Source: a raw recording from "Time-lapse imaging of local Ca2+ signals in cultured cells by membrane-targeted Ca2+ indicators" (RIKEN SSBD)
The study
Ca2+ indicators anchored to the plasma membrane (Lck) or to the cytosolic face of the endoplasmic reticulum (OER) were used to image spontaneous local Ca2+ signals in dissociated rat cultures. The collection has two astrocytes, each recorded with both indicators at different times, and one neuron.

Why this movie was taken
It is the ER-surface recording of an unstimulated rat cortical astrocyte in a neuron-astrocyte culture revived from frozen stock, co-transfected with Lck-RCaMP2 and OER-GCaMP6f. Only OER-GCaMP6f is shown; it brightens with Ca2+ next to the ER, not inside it, and Ca2+ diffusing from elsewhere can also light it. The Lck-RCaMP2 recording began 4 min earlier. There are 241 frames, about 0.5 s apart, 0 to 119.9 s; 0.263 µm/pixel. Left: fluorescence in grey, fixed contrast, background-subtracted, not bleach-corrected. Right: same field as smoothed dF/F, black-red-yellow-white from 0.03 to 0.30, against a running median of about 40 s. Amplitudes there are understated, decreases and slow changes do not show, fine speckle is noise, and small movements can give spots. No motion correction. The recording was not chosen for its content and may be uneventful.

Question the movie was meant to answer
Does Ca2+ next to the ER change spontaneously in this astrocyte, and if so where, when and how far?

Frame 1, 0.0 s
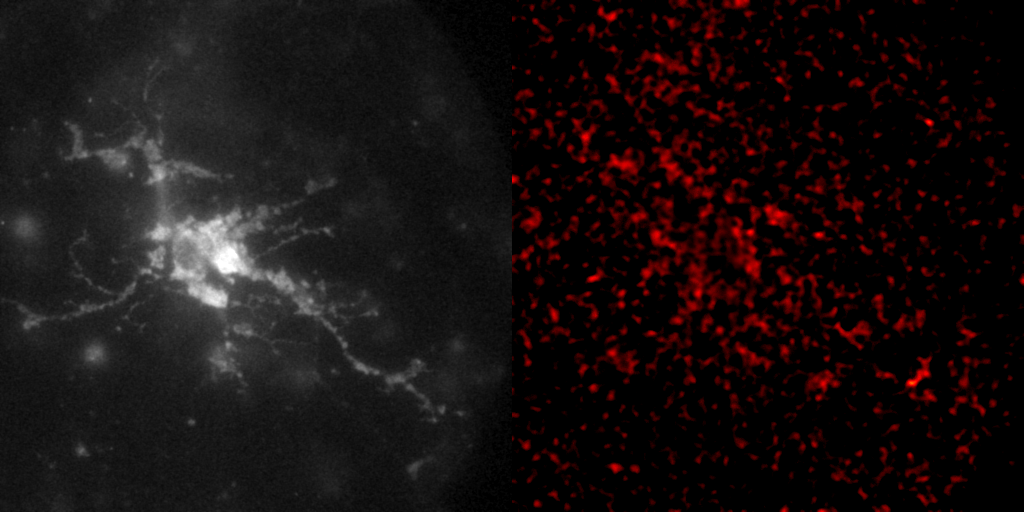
The labelled cell is a cortical astrocyte, and its ER runs from the soma far out into its branches: OER-GCaMP6f marks a dense perinuclear mass, thinner beaded processes and small tufts near their ends. A dimmer rounded area within the soma is probably the nucleus. Grey-level differences between these regions mostly follow how much ER and indicator lie there, plus cell thickness, so the bright soma does not by itself mean high Ca2+.

In astrocytes generally, SERCA pumps keep the ER loaded with Ca2+. IP3 receptors, largely type 2, release it when Gq-coupled receptors sense transmitters such as glutamate or ATP, or when basal IP3 and Ca2+ drift past threshold. Released Ca2+ can recruit neighbouring receptors, so an event may stay local or spread as a wave. Entry across the plasma membrane can also reach this sensor, which therefore cannot identify the source alone. With no stimulus, the recording asks whether such events arise spontaneously.

The astrocyte shows no convincing Ca2+ event yet. The dF/F is mostly speckle, slightly denser over the soma, where early, unbleached fluorescence could contribute. A stronger patch on the distal branch toward the lower right may be a small local rise, but one frame cannot separate that from noise or movement.

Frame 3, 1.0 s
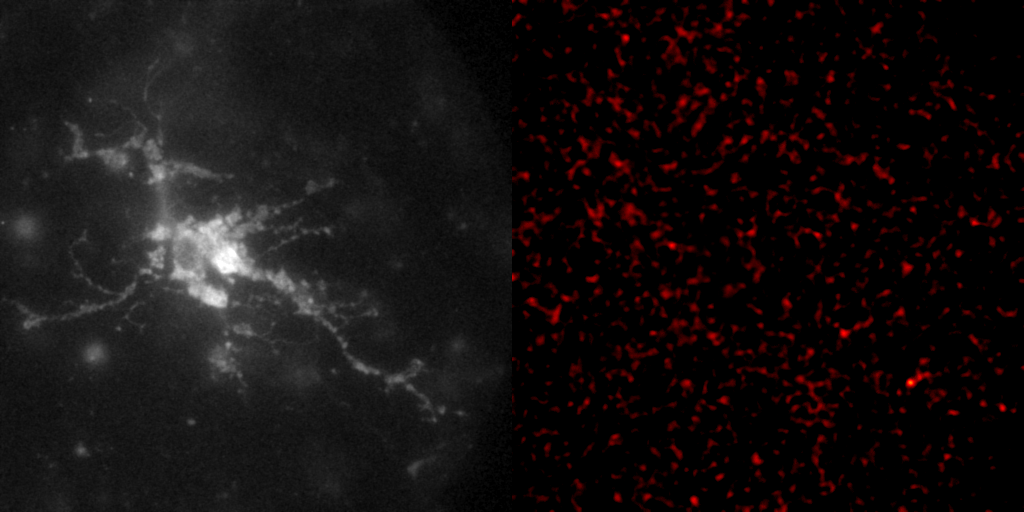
The astrocyte remains near rest, with one candidate local signal at the branch point of its long distal process, beside the small side tuft. The patch noted there at 0.0 s is still present at 0.5 and 1.0 s. It has shrunk from a stretch reaching into the tuft to a compact spot at the fork, while the surrounding speckle rearranges from frame to frame. That persistence makes random noise less likely. It could be the tail of a small Ca2+ rise that began before recording, with SERCA and plasma-membrane pumps probably clearing the Ca2+. No onset was captured, though, and a slight shift of this bright, sharp-edged fork could also leave a fixed spot, so it stays provisional.

The denser signal over the soma thins within 0.5 s, but so does the speckle outside the cell. This favours early bleaching or illumination settling over a somatic Ca2+ fall. No wave travels along any process.

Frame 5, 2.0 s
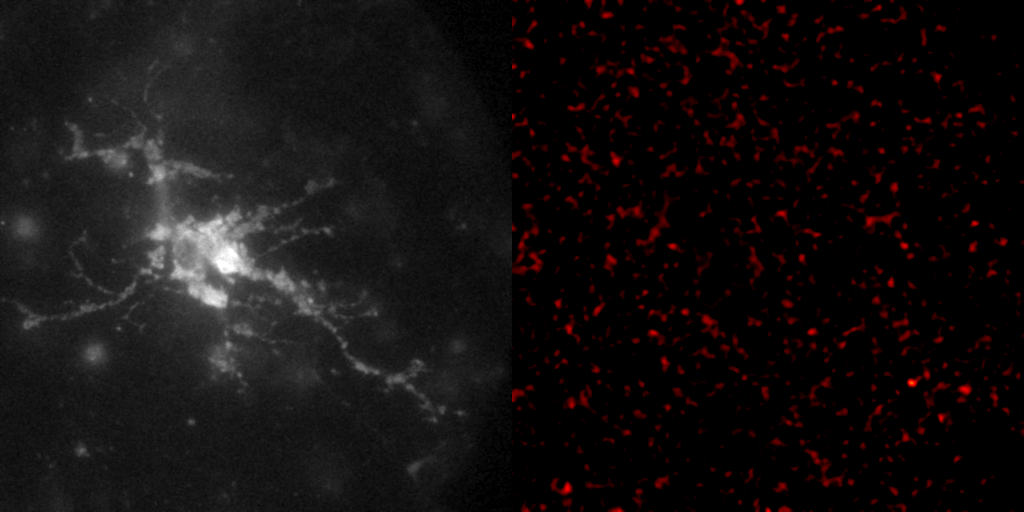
The astrocyte stays at rest through this second: no Ca2+ rise begins next to the ER in the soma, and none travels along a process. The soma is the most informative place for this, because its abundant OER-GCaMP6f gives a steadier signal. Its dF/F is now sparser than the surrounding speckle, so a sizeable fast release there would probably show. Either IP3 receptors are mostly closed, or any openings are too small or brief to detect at this frame interval.

The candidate at the fork of the long distal process persists without spreading. It weakens at 1.5 s and is compact and stronger again at 2.0 s. A clearing Ca2+ transient should mostly decline, so this flicker weakens the earlier idea of a decaying tail. Repeated small releases remain possible, but a slight shift of the fork plus noise is at least as likely, since similarly strong spots now appear off the labelled cell.

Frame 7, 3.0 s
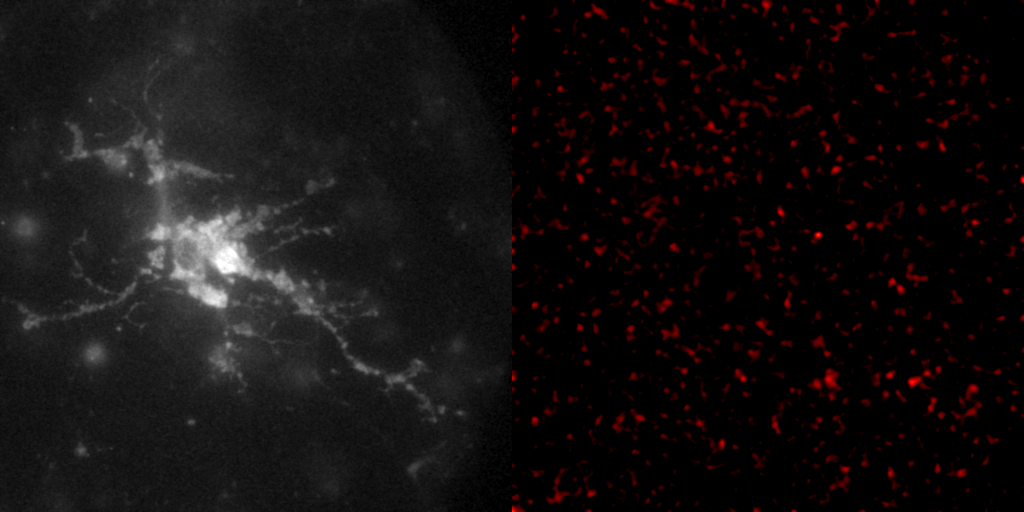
The astrocyte stays at rest for another second, with no Ca2+ rise filling the soma or moving along a branch. If IP3 receptors are opening, their release is too small or brief to stand out. The one lasting candidate, at the fork of the long distal process, stretches toward the side tuft at 2.5 s and is compact again at 3.0 s. It has now recurred there for 3 s, so noise alone is unlikely. With no clear onset, decay or spread, however, a small offset of this sharp fork from its median position still fits at least as well as sustained local release.

Two other spots do not qualify as events. A compact one beside a thin process on the same side of the soma appears only at 3.0 s. A patch that strengthens from 2.5 to 3.0 s lies off the distal process, near a dim out-of-focus area, so it cannot be assigned to this astrocyte's ER.

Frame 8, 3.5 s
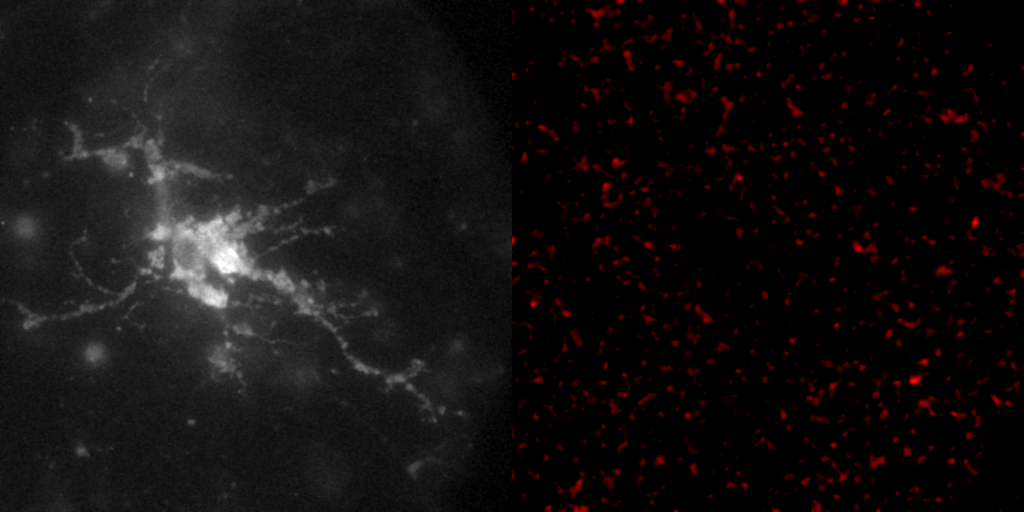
The astrocyte stays at rest for another half second: Ca2+ next to the ER does not rise across the soma, and no signal advances along a branch. The two doubtful spots from 3.0 s, the compact one beside the thin process and the patch off the distal process, are both gone by 3.5 s. Neither left a decaying or spreading signal, so noise explains them better than Ca2+ release. A very brief opening of a few IP3 receptors could vanish this fast, but one frame cannot show it.

Only the fork of the long distal process keeps its signal, still compact and about as strong, with a weaker spot toward the side tuft. It has not grown or recruited the ER on either side, as a regenerative release would probably do. A steady local Ca2+ elevation remains possible, but a small positional offset of the fork still fits at least as well.

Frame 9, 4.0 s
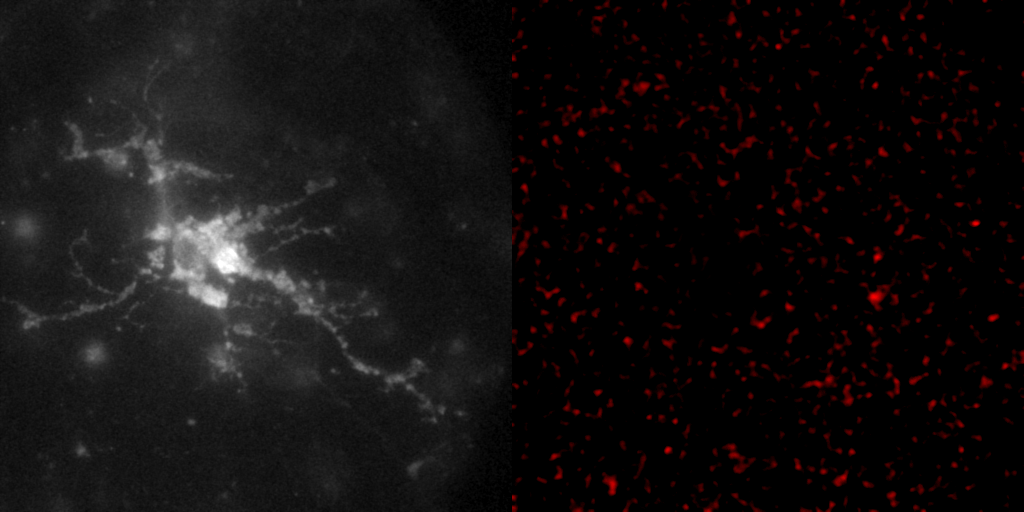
The astrocyte still shows no somatic or travelling Ca2+ rise next to its ER, but a new candidate appears among the fine side branches off the proximal part of the long process. A compact dF/F patch brightens near their tips at 4.0 s, where only faint speckle lay at 3.5 s. A few IP3 receptors could have opened there, or Ca2+ could have entered across the nearby plasma membrane, since thin branches have little volume to dilute it. One frame of dim, noisy signal cannot establish either. Persistence or spread along the branch would strengthen the case.

At the fork of the long distal process, the signal weakens and stretches toward the side tuft. This could be decay, but it has flickered this way before. A small spot that holds its place beyond the labelled branches in both frames shows that persistence alone does not prove Ca2+ release in this astrocyte.

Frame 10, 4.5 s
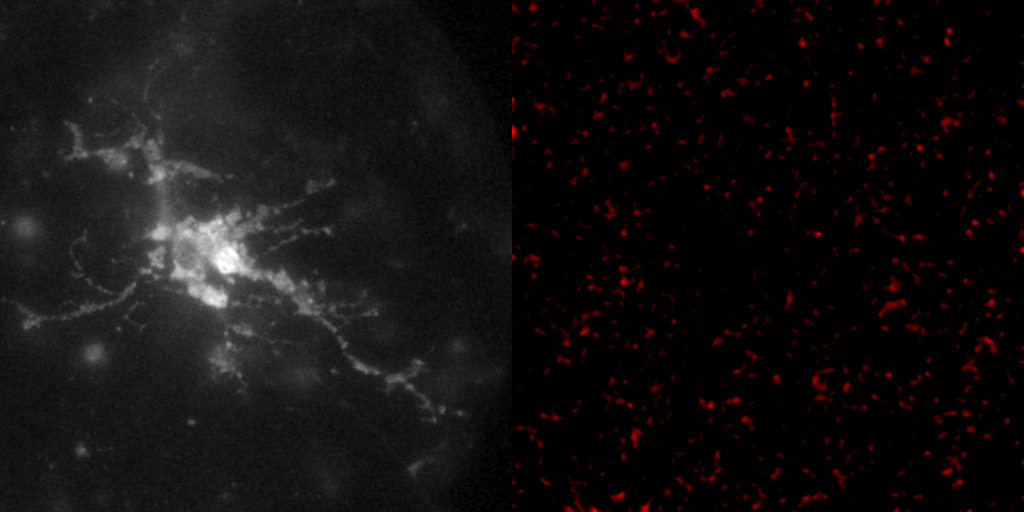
The astrocyte remains at rest, and the new candidate among the fine side branches of the long process does not develop into a clear Ca2+ event. The compact patch from 4.0 s is gone half a second later. A weaker, elongated patch lies slightly farther out, near the branch tips. Ca2+ spreading outward could leave such a trace, but the patch is no stronger than speckle off the cell, so two unrelated noise spots are at least as likely. Any local release there was probably small and brief.

At the fork of the long distal process, no compact signal now stands out from the speckle. This could be clearance of a local rise or a return toward the fork's median position; its earlier flicker prevents a choice. The patch near the dim out-of-focus area recurs as a curved shape, still unassignable to this astrocyte. The soma stays quiet, so no cell-wide ER release is under way.

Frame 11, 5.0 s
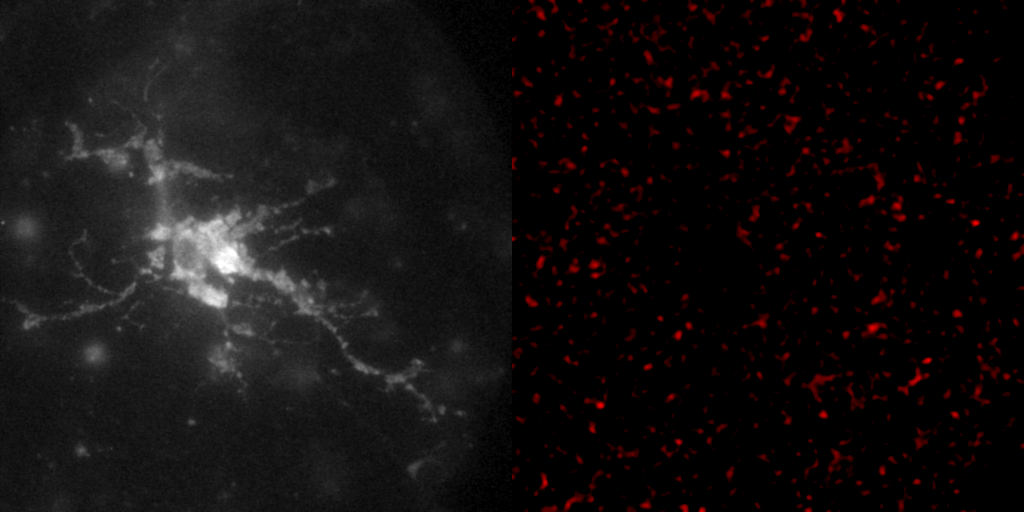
The astrocyte stays at rest overall, but the fork of its long distal process regains its signal within half a second. Only weak spots remained there at 4.5 s; at 5.0 s an elongated patch covers the fork and a separate spot sits near the end of the side tuft. This argues against the one-way clearance considered at 4.5 s. Repeated small releases from the same ER, or local Ca2+ entry, could do this. So could the fork moving slightly back and forth, since the signal again follows this sharp-edged structure without spreading past it. The grey image shows no obvious brightening there to settle the choice.

Among the fine side branches, the elongated patch from 4.5 s does not continue outward. A fainter patch near the tips and a stronger one just off the labelled branches replace it, which supports noise over a travelling Ca2+ signal. The soma remains quiet, so nothing has recruited ER release across the cell.

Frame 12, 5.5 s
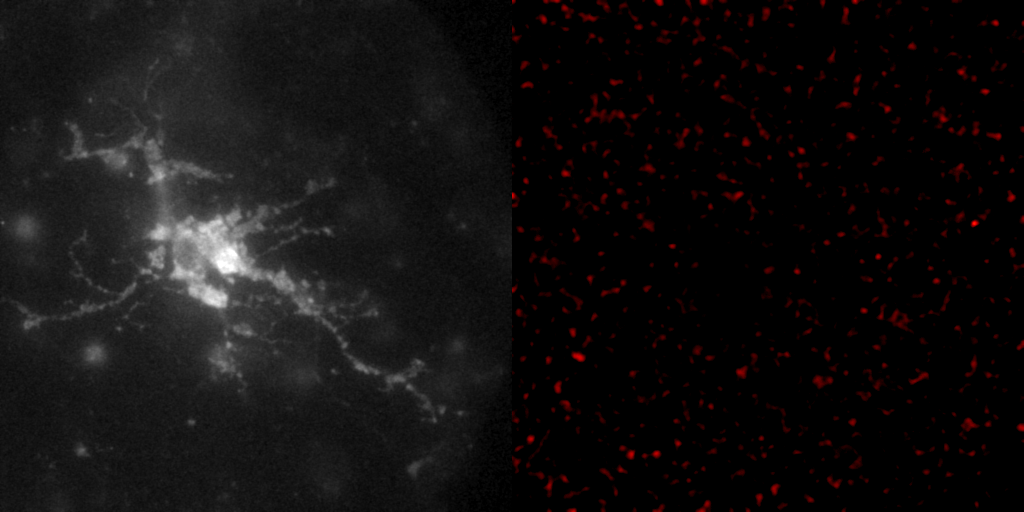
The astrocyte stays at rest, with no Ca2+ rise next to the ER of the soma and none advancing along a branch. At the fork of the long distal process, the signal that returned at 5.0 s has already shrunk to a weaker, narrow streak, and the separate spot near the end of the side tuft is gone. A small release cleared by SERCA could fade this quickly, but the fork has now risen and fallen within about a second without spreading. That is no larger than its earlier flicker, so it does not count as an event.

Near the fine side branches, the two 5.0 s patches give way to a faint, irregular one just beyond the visible tips. Because the position changes each frame without a connected path, noise remains likelier than Ca2+ moving through the ER-containing branches. Any IP3-receptor openings here are still too small or brief to distinguish.

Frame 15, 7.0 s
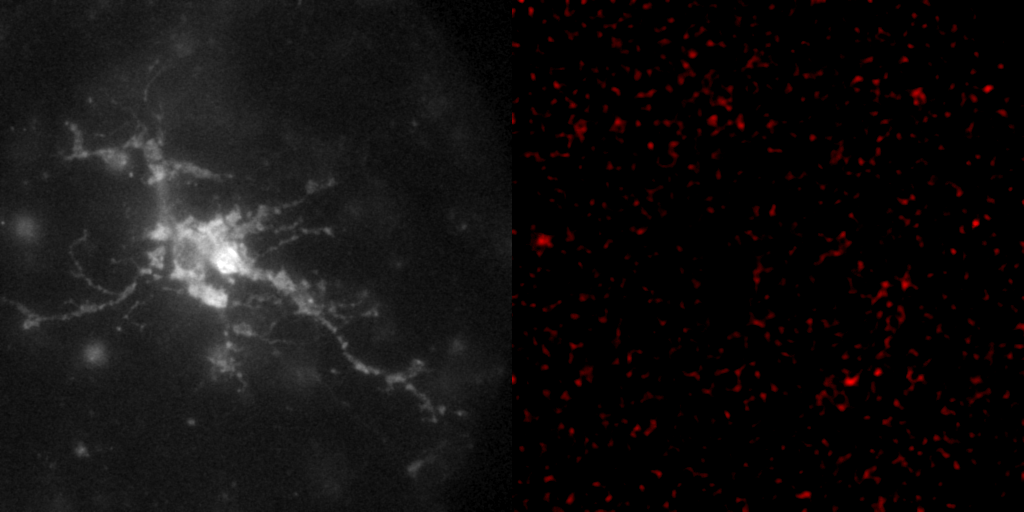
The astrocyte stays at rest from 5.5 to 7.0 s: Ca2+ next to the ER does not rise across the soma, and no signal advances along a branch.

The fine side branches of the long process give the only new hint. A compact patch appears just beyond their visible tips at 6.5 s and holds its place at 7.0 s, when weaker spots scatter around the tips. Brief IP3-receptor openings or Ca2+ entry in these thin endings could produce this. However, the patch sits mostly off the labelled ER, and a spot far from the cell recurs in its own fixed place too, so two frames do not make it an event.

The fork of the long process keeps its weak, shape-changing signal without growing. The strongest spot at 7.0 s lies beside the long process rather than on it and appears in that frame alone, so it is probably noise.

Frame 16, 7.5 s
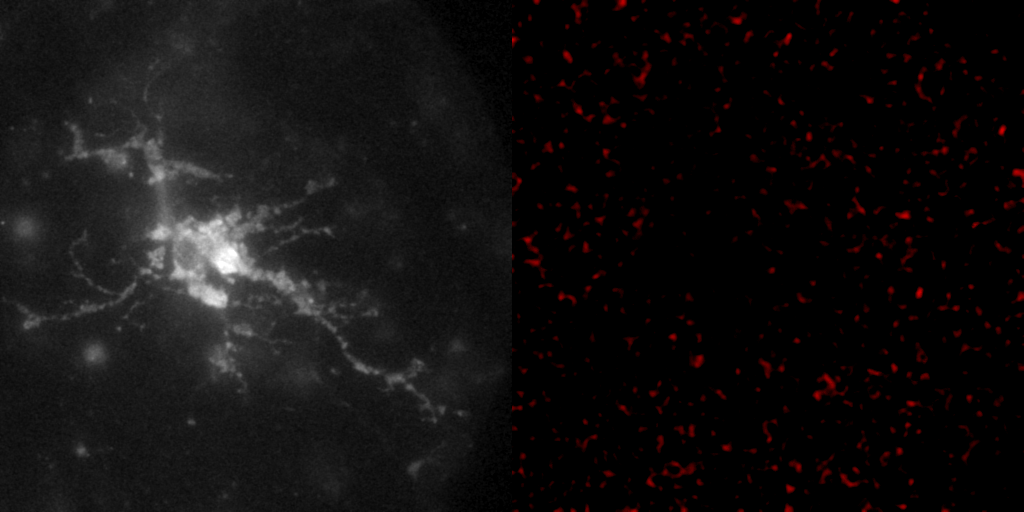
The astrocyte stays at rest for another half second. The soma, where OER-GCaMP6f is most abundant, remains nearly free of dF/F signal, and no Ca2+ rise travels along a branch.

The hint beyond the tips of the fine side branches does not survive. The patch that held its place from 6.5 to 7.0 s is gone, and the nearest strong spot lies farther from any labelled ER. This could be clearance of a very brief release or entry, but without a decaying remnant on the branches, noise is likelier. The strong spot beside the long process also disappears, as expected for noise.

At the fork of the long process, only weak, separate spots remain, so any ER release there is not building. A patch near the dim out-of-focus area strengthens from a fainter trace at 7.0 s. It could reflect out-of-focus Ca2+ changes or noise, and it still cannot be assigned to this astrocyte.

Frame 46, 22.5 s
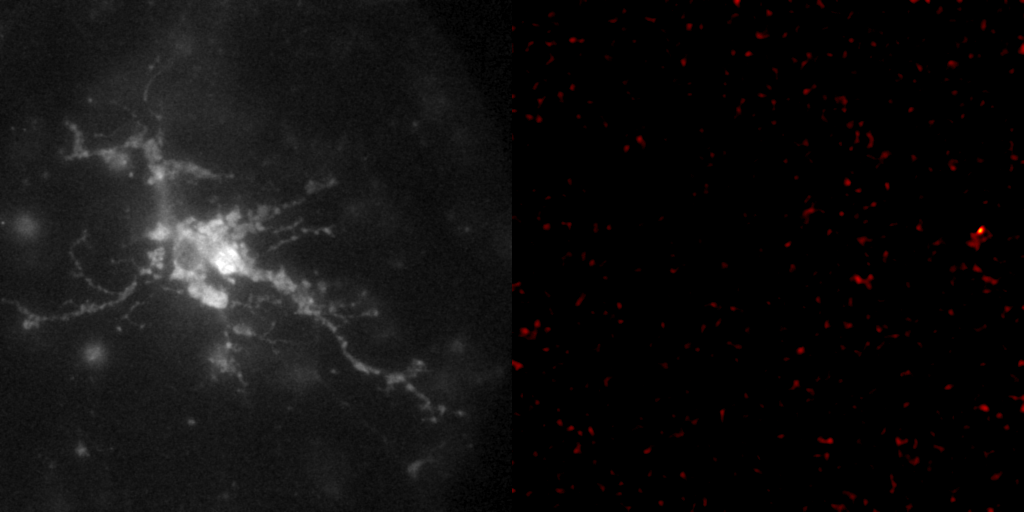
The astrocyte rearranges the ER at the fork of its long distal process, and this gives a spot that looks like slow Ca2+ release but probably is not. The spot emerges at about 10 s, is strongest near 14.5 s and fades into the speckle by about 21 s. While it lasts, the soma-ward part of the fork's ER swelling brightens by about 7%, the tip-ward part dims by a similar amount, and the swelling as a whole only follows the slow bleaching seen along the neighbouring process. Ca2+ next to the ER should raise the total, so ER membrane shifting within the swelling, or a small local change of shape or focus, fits better than IP3-receptor opening. Astrocyte ER is mobile in general, and such shifts can produce positive spots because decreases do not show.

Fainter single-view flickers, in the proximal long process at 16.0 s (about 9%) and at a side-branch tip at 20.0 s (about 15%), lie on the astrocyte's ER and could be very small releases, but are too brief to confirm.

A second lasting spot, from 14.0 to 26.5 s, lies well beyond the branches, beside a dim particle that shifts about 1 µm at this time, so movement explains it. The soma stays quiet.

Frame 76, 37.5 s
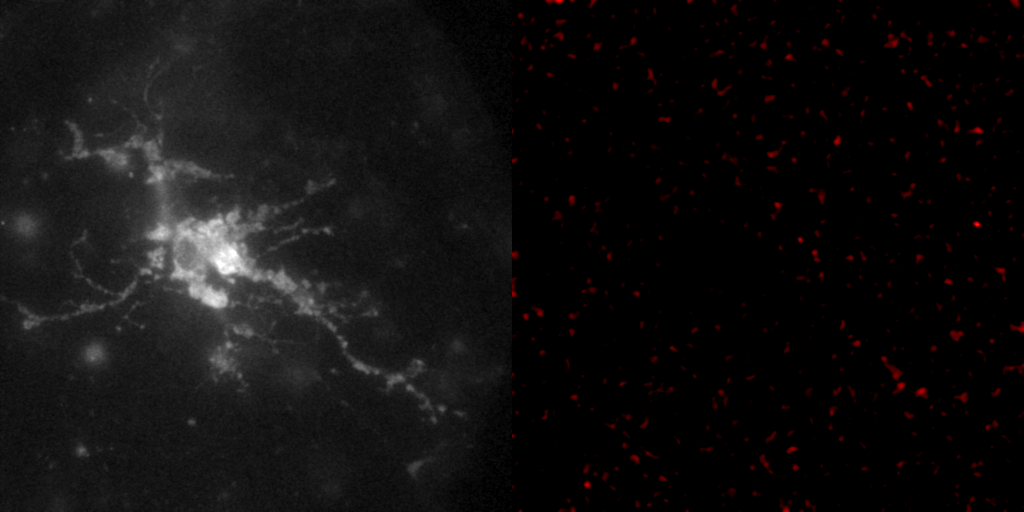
The astrocyte is mostly at rest, but one of its fine twigs probably gives a very small Ca2+ event at 36.5 s. The twig lies on the opposite side of the soma from the long distal process, near the base of the thin processes there. Its OER-GCaMP6f signal jumps by about 17% between 36.0 and 36.5 s, is near 10% at 37.0 s and is back at rest by 37.5 s. A jump within half a second followed by a fading remnant is what a short opening of a few IP3 receptors, or brief Ca2+ entry into a volume this small, would give. It is only a few micrometres across and recruits nothing nearby, so it remains a probable rather than a proven event.

At 37.5 s an elongated patch and several compact spots lie along the long process at and beyond the fork. They are weak, and this fork's ER was shifting from 10 to 20 s, so movement or speckle explains them at least as well as release. From 25.0 to 35.0 s no branch holds a signal above speckle. The soma stays quiet, and the spot beyond the branches is gone by 27 s.

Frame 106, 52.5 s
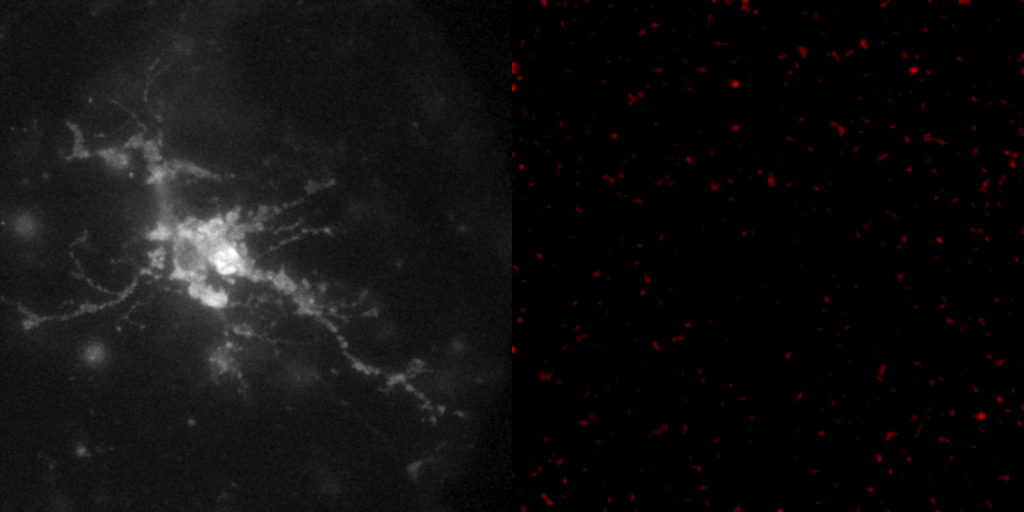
The astrocyte now produces small, brief Ca2+ events in its thinnest branches, on the opposite side of the soma from the long distal process. A small forked twig there brightens by about 15% at 46.0 s, holds at 46.5 s and fades by 47.5 to 48 s. At 51.0 s a patch about 4 µm across appears at the tip of the thin curved branch, again about 15% above rest; half of it is left at 51.5 s and it is gone by 52.0 s. Neither spreads along its branch. The sudden onset and fading remnant in place look like Ca2+ rather than noise or drift. A few IP3 receptors may have opened, or Ca2+ may have entered across the membrane; so little cytosol surrounds the ER here that a small flux would be enough. Buffers, diffusion and pumps then clear it.

The hint along the long process at 37.5 s does not develop. The weak signal that returns at the fork near 45 to 47.5 s comes while one part of the fork's ER swelling brightens and the other dims, so ER rearrangement explains it better than repeated release. A spot beside the proximal long process at 50.0 s lasts one view and leaves no trace in the raw fluorescence. The soma stays quiet throughout.

